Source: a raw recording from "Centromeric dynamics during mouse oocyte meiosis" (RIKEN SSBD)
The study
Confocal time-lapses of mouse oocytes in meiosis, made to follow SUMO, PIAS ligases, Sgo2 and PP2A at centromeres, and centromeric cohesion.

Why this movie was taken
It is one of a set of oocytes expressing tagged SUMO2 or SUMO3, in a conjugatable (gg) or a non-conjugatable (ga) form, apparently so that the forms can be compared. Going by the folder name, this oocyte expresses SUMO2 gg. Green is the tagged SUMO; magenta is not named for this set and is probably H2B-mCherry (chromosomes). Single view, 30 µm field, 0.085 µm per pixel. Each frame is a maximum projection of 10 planes 2.7 µm apart, so objects at different depths can overlap. 15 frames, about 9.41 min apart, 0 to 131.7 min; the meiotic stage at the start is not recorded. It is one of two recordings in the session, probably consecutive parts. No treatment is stated. Whole-field jumps are probably re-centring. Images are smoothed, gamma 0.8, with one fixed contrast per channel; bleaching is uncorrected. Nobody chose it for what it shows, and it may be uneventful.

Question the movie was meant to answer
Where is conjugatable SUMO2 in the oocyte relative to the magenta signal, and does its distribution or brightness change over time?

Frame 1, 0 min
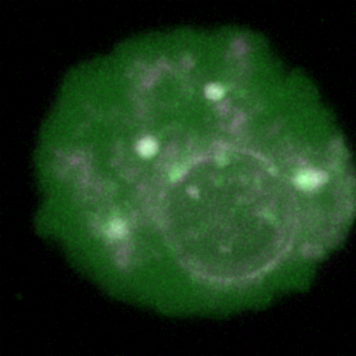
This is probably the nucleus (germinal vesicle, GV) of a fully grown mouse oocyte in prophase I arrest, not the whole cell. The SUMO2-filled body is about 27 µm across, whereas a mouse oocyte measures about 80 µm. The dark surround would then be cytoplasm with little SUMO2, and the roughly 11 µm sphere inside would be the nucleolus. If the second marker is H2B, chromatin rims this nucleolus but also extends as patches through the nucleoplasm, suggesting a surrounded or partly surrounded nucleolus; the fully surrounded state accompanies transcriptional silencing and meiotic competence in other work.

SUMO2's C-terminal diglycine lets E1, UBC9 and ligases such as PIAS proteins attach it to target lysines; the ga form cannot be joined. The tag reports free and conjugated SUMO2 together, so the comparison tests which accumulations require conjugation.

SUMO2 now fills the nucleoplasm, is slightly weaker over the nucleolus than in the chromatin-rich nucleoplasm around it, and concentrates in four large bodies and smaller foci along the nucleolar rim. The large bodies also carry the chromatin marker, so they are probably clustered pericentromeric heterochromatin, where endogenous SUMO also gathers in mouse oocytes, as it does along the nucleolar rim [PMC9194678]; overexpression may enlarge them. Chromatin has not resolved into separate bivalents, and SUMO2 is still confined, so the nuclear envelope is probably intact. When CDK1 activates, the envelope should break down and release the soluble pool.

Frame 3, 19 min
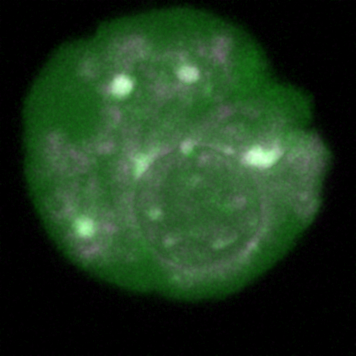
The nucleus is still holding its SUMO2 pool, so the envelope has probably not broken down. Its outline is reshaping, though: the scalloped edge at 0 min is smoother on several sides by 19 min, while a notch forms between two lobes near the nucleolus. In other mouse oocytes, cytoplasmic actin and microtubules push on the envelope in this way. That is a likely cause here, and envelope slackening before breakdown is a less certain one.

The chromatin-associated SUMO2 bodies persist but are mobile. One moves about 4 µm away from the nucleolus, mostly in the first 9 min, while the body near the lower left of the nucleus keeps its distance, so simple in-plane rotation does not explain it. Active stirring of the nucleoplasm is a plausible driver. The brightest body moves closer to the nucleolus and becomes elongated, by deformation or by turning. Foci over the nucleolus also shift, perhaps as its chromatin shell rolls. The nucleoplasmic level shows no clear change, and chromatin has not resolved into bivalents.

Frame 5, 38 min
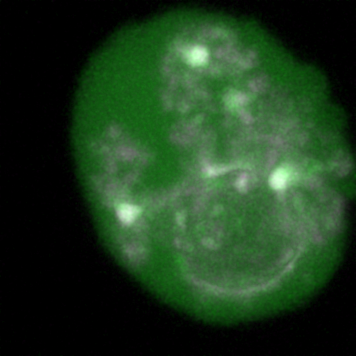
The nucleus still confines its SUMO2 pool behind a clear boundary at 38 min, so the envelope is probably intact. Its contents rearrange mainly after 28 min, as the nucleus becomes more oval. The two bodies farthest from the nucleolus turn about each other by roughly 40°. One ends about 2 µm farther from the lower-left body, while the brightest body comes about 2 µm closer to it. Out-of-plane turning of the nucleus could change these projected distances; envelope pushing and nucleoplasmic stirring are alternatives.

Chromatin now forms more distinct clusters, leaving a wide, SUMO2-filled nucleoplasmic gap, with a faint strand running from the lower-left body toward the nucleolus. This may be early condensation, but a changed viewing angle could look similar, and no separate bivalents appear.

SUMO2 remains enriched with chromatin as its bodies change shape. The brightest, stretched at 28 min, is compact again, suggesting reversible deformation or reorientation. The lower-left body becomes angular, perhaps pulled by attached chromatin, while another looks fainter and more diffuse; dispersal is unproven.

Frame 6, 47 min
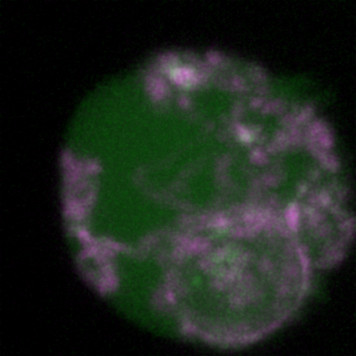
The nucleus appears to be entering meiotic resumption: chromatin compacts into denser, sharper clumps while SUMO2 leaves the bodies it occupied. Within one interval, the lower-left body and the one beside the nucleolus lose most of their SUMO2 but keep chromatin. The two farthest bodies retain weaker SUMO2, in one as a patch beside a chromatin-rich core. This strengthens the reading of early condensation at 38 min and argues against inert aggregates. Release of bound partners is a likely cause; removal by SENP proteases could add to it, but the bodies dim in the same way in oocytes of this set that carry non-conjugatable SUMO3, so deconjugation is not required to explain it.

Chromatin has gathered along the envelope and around the nucleolus, leaving a larger chromatin-poor gap, but separate bivalents are not resolved. The nucleolus persists, and a granular patch of SUMO2 now stands out over it.

Nucleoplasmic SUMO2 also falls by roughly a third, yet it still ends at a clear boundary. The cytoplasm at the same time gains a faint SUMO2 signal, even several micrometres from the nucleus, so the envelope has probably become leaky before it comes apart. In starfish oocytes, too, the pores leak before the envelope ruptures, though that is not tested here.

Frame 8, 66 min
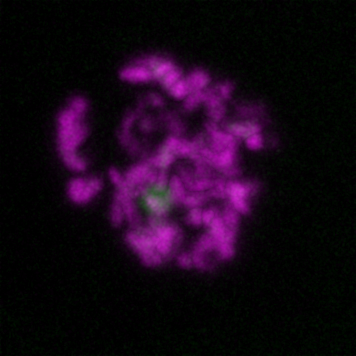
The oocyte has resumed meiosis: the nuclear envelope breaks down between 47 and 56 min, when the nucleoplasmic SUMO2 pool and its sharp boundary disappear within one interval. CDK1-driven disassembly of lamina and pores is the probable cause, and the dip in SUMO2 just before fits early leakage. Spreading into a cytoplasm roughly 25 times larger (assuming an 80 µm oocyte) accounts for the loss; the cytoplasmic signal does rise, though only to a few per cent or less of the former nuclear level, so no degradation need be invoked.

The nucleolus's smooth chromatin rim is also lost by 56 min, suggesting that it disassembles. Chromatin brightens, forms thicker segments and gathers from about 25 to 18 µm across, probably through condensation and cytoskeletal gathering. Individual bivalents remain unresolved.

A bound SUMO2 pool outlasts the soluble one. Several foci remain on chromatin at 56 min, including one at the lower-left body, so its loss at 47 min was incomplete. The largest, about 2.4 µm across, lies where the nucleolus had been and is probably left from its SUMO2-containing material. By 66 min most foci have faded to weak patches, but this large one is still clear, extending beyond its chromatin core, and a faint SUMO2 signal follows most of the chromatin. Bound or conjugated SUMO2 could give that signal.

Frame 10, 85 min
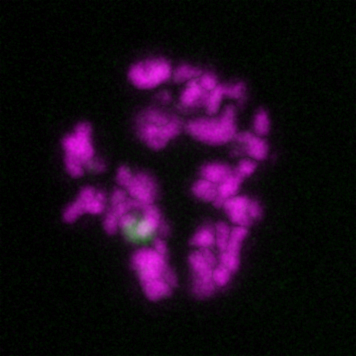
The chromosomes are individualising as the oocyte enters what is probably early prometaphase I. The chromatin web that crossed the centre at 66 min has resolved by 75 min into thick, sharp-edged clumps, and a faint loop closes into a compact one by 85 min. Condensin-driven compaction is the likely cause. Some clumps could be single bivalents, but touching and overlap in depth prevent a count.

Chromatin also clears a cleft between two groups that widens by 85 min, while the whole set lengthens from about 18 to 20.5 µm, so the earlier gathering has stopped. Because this projection shows little chromatin in the cleft at any imaged depth, the chromosomes may be moving around a growing microtubule mass, as in the prometaphase belt of other mouse oocytes; microtubules are not labelled here.

One SUMO2 patch persists, brightens at its core and tightens from about 2.2 to 1.8 µm, partly extending beyond its chromatin. The other discrete foci are gone by 75 min, leaving a faint SUMO2 signal over almost all the chromosomes, at about a tenth of the former nucleoplasmic level. So two pools remain: a compact body, which may be nuclear remnant material or an overexpression aggregate, and a thin coat on chromatin that does not single out centromeres at this resolution.

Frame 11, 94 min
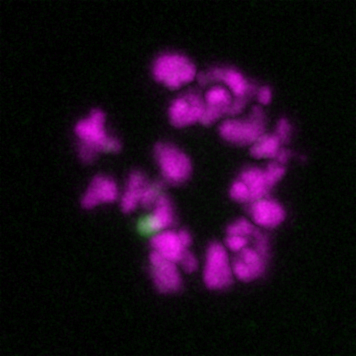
The chromosomes are opening out into a ring, which supports the prometaphase belt suggested at 85 min. The cleft becomes a broad cavity, its largest clear circle growing from about 3.7 to 4.4 µm as the two sides move apart, while the whole set changes little in overall size. A shell of chromosomes all around a ball would still place some chromatin over the centre of this projection, so a ring seen roughly end-on fits better. In other mouse oocytes chromosomes move along the surface of a spherical spindle to the rim of its future equator [PMC12457643]; a growing microtubule mass probably drives this here, although tilting of the set could contribute. Chromatin clumps also separate further: an oval one now stands alone at the cavity's edge, though its origin is unclear, and two clumps remain outside the ring.

The main SUMO2 patch contracts from about 1.8 to 1.5 µm and protrudes from its chromatin on the side away from the cavity. Its peak brightens slightly while its total signal falls, which fits a body that compacts and sheds some SUMO2. Fainter SUMO2 still covers most of the chromosomes and is stronger at several small sites, so chromatin as a whole keeps a weak pool.

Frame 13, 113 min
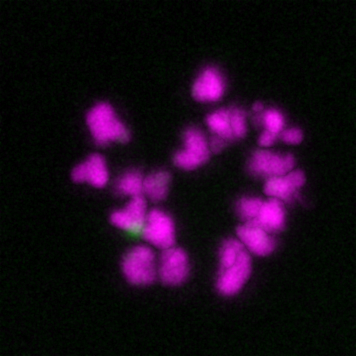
The oocyte is still in early prometaphase I, and its chromatin is resolving into units that are probably bivalents. By 113 min about 17 to 20 partly touching clumps can be picked out, close to the 20 bivalents expected in mouse, though depth overlap keeps the count approximate. The crowded upper arc and the chromatin beside the SUMO2 patch both separate into distinct units, probably through continued condensation and microtubule-driven spreading.

The prometaphase belt persists and begins to turn clockwise as a set, by about 20° between 94 and 113 min. Its cavity widens slightly, to about 5 µm, while the overall span stays near 20 µm. The lower gap opens to about 2 µm, and the previously isolated oval clump joins the upper arc. Several clumps remain outside the belt, with no plate forming; in other mouse oocytes a stable bipolar spindle takes about 3.4 h after envelope breakdown [PMC7253481], so none is due yet.

The main SUMO2 patch overlaps its chromatin at 103 min. At 113 min it is a round body of about 1.3 µm lying partly over one clump's edge, and its signal is about half that at 103 min. Loss of SUMO2 could explain this, but so could a small body slipping between widely spaced planes. Fainter SUMO2 persists across most chromosomes, with a few stronger points, but it is beginning to fade relative to the cytoplasm.

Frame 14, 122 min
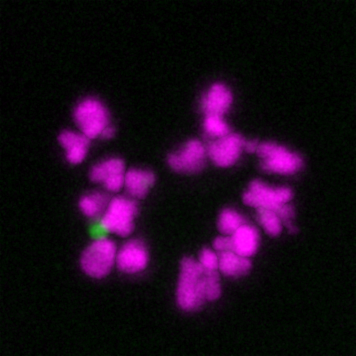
The chromosome belt keeps turning as a unit in early prometaphase I. The clumps keep their order: those on the right move down, those at the bottom move left, and those on the left move left and up, a clockwise turn of about 14° while the span stays near 20 to 22 µm. The microtubule mass may be rotating with its chromosomes, or the whole oocyte may have turned. The cavity also widens, its clear circle growing from about 5 to 6 µm, consistent with continued outward pushing. No plate forms.

The main SUMO2 body is bright again, round and about 1.2 µm across, so at least part of its dimness at 113 min came from its depth. It now lies mostly outside chromatin, apparently beside a different clump from the one it edged before, and has slipped about 1 µm relative to the set. That speaks against stable attachment to one centromere; a chromosome-associated SUMO2 body or aggregate fits better. A faint SUMO2 point persists on the clump bordering the cavity, while the weak signal on the other chromosomes keeps fading.

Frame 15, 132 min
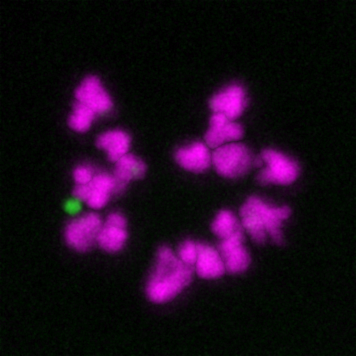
The chromosome belt keeps turning as a unit, probably carried by its microtubule mass. Chromosomes on the right move down, those at the bottom move left and those on the left move up, about 12° more clockwise. A steady turn in one direction since about 94 min argues against a single jolt, but slow turning of the whole oocyte remains possible. The left group shifts outward and the gap between it and the lower arc stays open, but the central clear space stays about 6 µm across, so the belt is no longer measurably widening. No plate forms; this is still prometaphase I.

The SUMO2 body, now about 1 µm across and brighter at its core, travels roughly 3 µm with its neighbouring chromosomes and slips about 1 µm outward relative to the turning set. It now shows almost no chromatin overlap at any imaged depth, so it is not simply a centromere signal. A SUMO2-rich condensate or overexpression aggregate, loosely held by the spindle or chromosomes, fits better. A faint SUMO2 point persists on the clump bordering the cavity and a weaker one or two elsewhere, favouring a small chromatin-bound pool. On the remaining chromosomes SUMO2 has faded to a level only just above the cytoplasm.

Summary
This oocyte leaves prophase I arrest and enters meiosis. At 0 min its germinal vesicle holds a large SUMO2 pool, with stronger SUMO2 in chromatin-associated bodies and along the nucleolar rim. Until 38 min the nucleus reshapes and its bodies move, probably through cytoskeletal pushing and nucleoplasmic stirring. By 47 min chromatin compacts, two bodies lose most of their SUMO2, the nucleoplasmic pool dips and the cytoplasm gains a trace, so the envelope is probably already leaking. Between 47 and 56 min the pool and its boundary vanish: the envelope breaks down, probably through CDK1-driven disassembly, and SUMO2 dilutes into a much larger cytoplasm. The nucleolar rim goes too. Chromatin then gathers, condenses and, from 75 to 113 min, resolves into about 17 to 20 clumps, probably bivalents. From 94 min these form a ring, consistent with a prometaphase belt around unlabelled microtubules, which turns slowly from then on. No metaphase plate or division appears by 132 min. One SUMO2 body persists, probably from material at the nucleolar site, compacts from about 2.4 to 1 µm and ends beside the chromosomes.

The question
The movie answers partly. Tagged SUMO2 is mainly nuclear before envelope breakdown, diffuse in the nucleoplasm and enriched in bodies that overlap chromatin (0 and 38 min). It falls by about a third by 47 min, and the diffuse pool is gone by 56 min, too abruptly for bleaching alone. A faint SUMO2 signal, about a tenth of the former nucleoplasmic level, then follows most chromosomes (66 to 94 min) and its excess over the cytoplasm falls by about half between 85 and 132 min. One bright body and a few faint points stand out from it, and by 132 min the body is separate from chromatin. Two oocytes of this set with non-conjugatable SUMO3 also show the nuclear pool, the bright bodies, the dip before breakdown and a fading trace on chromosomes, so none of these shows conjugation by itself; a non-conjugatable SUMO2 was not available for comparison. Centromeres are unmarked, so weak centromeric SUMO2 is not excluded.

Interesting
1. SUMO2 leaves two chromatin bodies by 47 min, before the nuclear boundary disappears but as the cytoplasm begins to gain SUMO2. Leakage with release of bound partners could explain it, and the same loss with non-conjugatable SUMO3 argues that deconjugation is not required. Moderately sure of the order, unsure of the cause. Test: finer time and depth sampling with a lamin marker and an inert nuclear tracer, and SENP inhibition or depletion.

2. One SUMO2 body outlasts the soluble pool, compacts and ends off the chromosomes, still moving with them at 132 min. A similar body, also shrinking and leaving chromatin, appears in two of the three other conjugatable oocytes compared (one SUMO2, one SUMO3) but in neither non-conjugatable SUMO3 oocyte, so its persistence may need conjugation; numbers are small, and expression may differ. It could be a condensate of nucleolar remnant material or an overexpression aggregate. Confident that it is separate at 132 min; its nucleolar origin is probable, not proven. Test: endogenous SUMO2/3 staining with PML, nucleolar and centromere markers, non-conjugatable SUMO2, lower expression, and photobleaching recovery.

3. The chromosome ring turns roughly 45° in one direction between 94 and 132 min. The microtubule mass could rotate before becoming bipolar, or the whole oocyte could turn. Low confidence in the cause. Test: image tubulin, kinetochores and the cell cortex together.

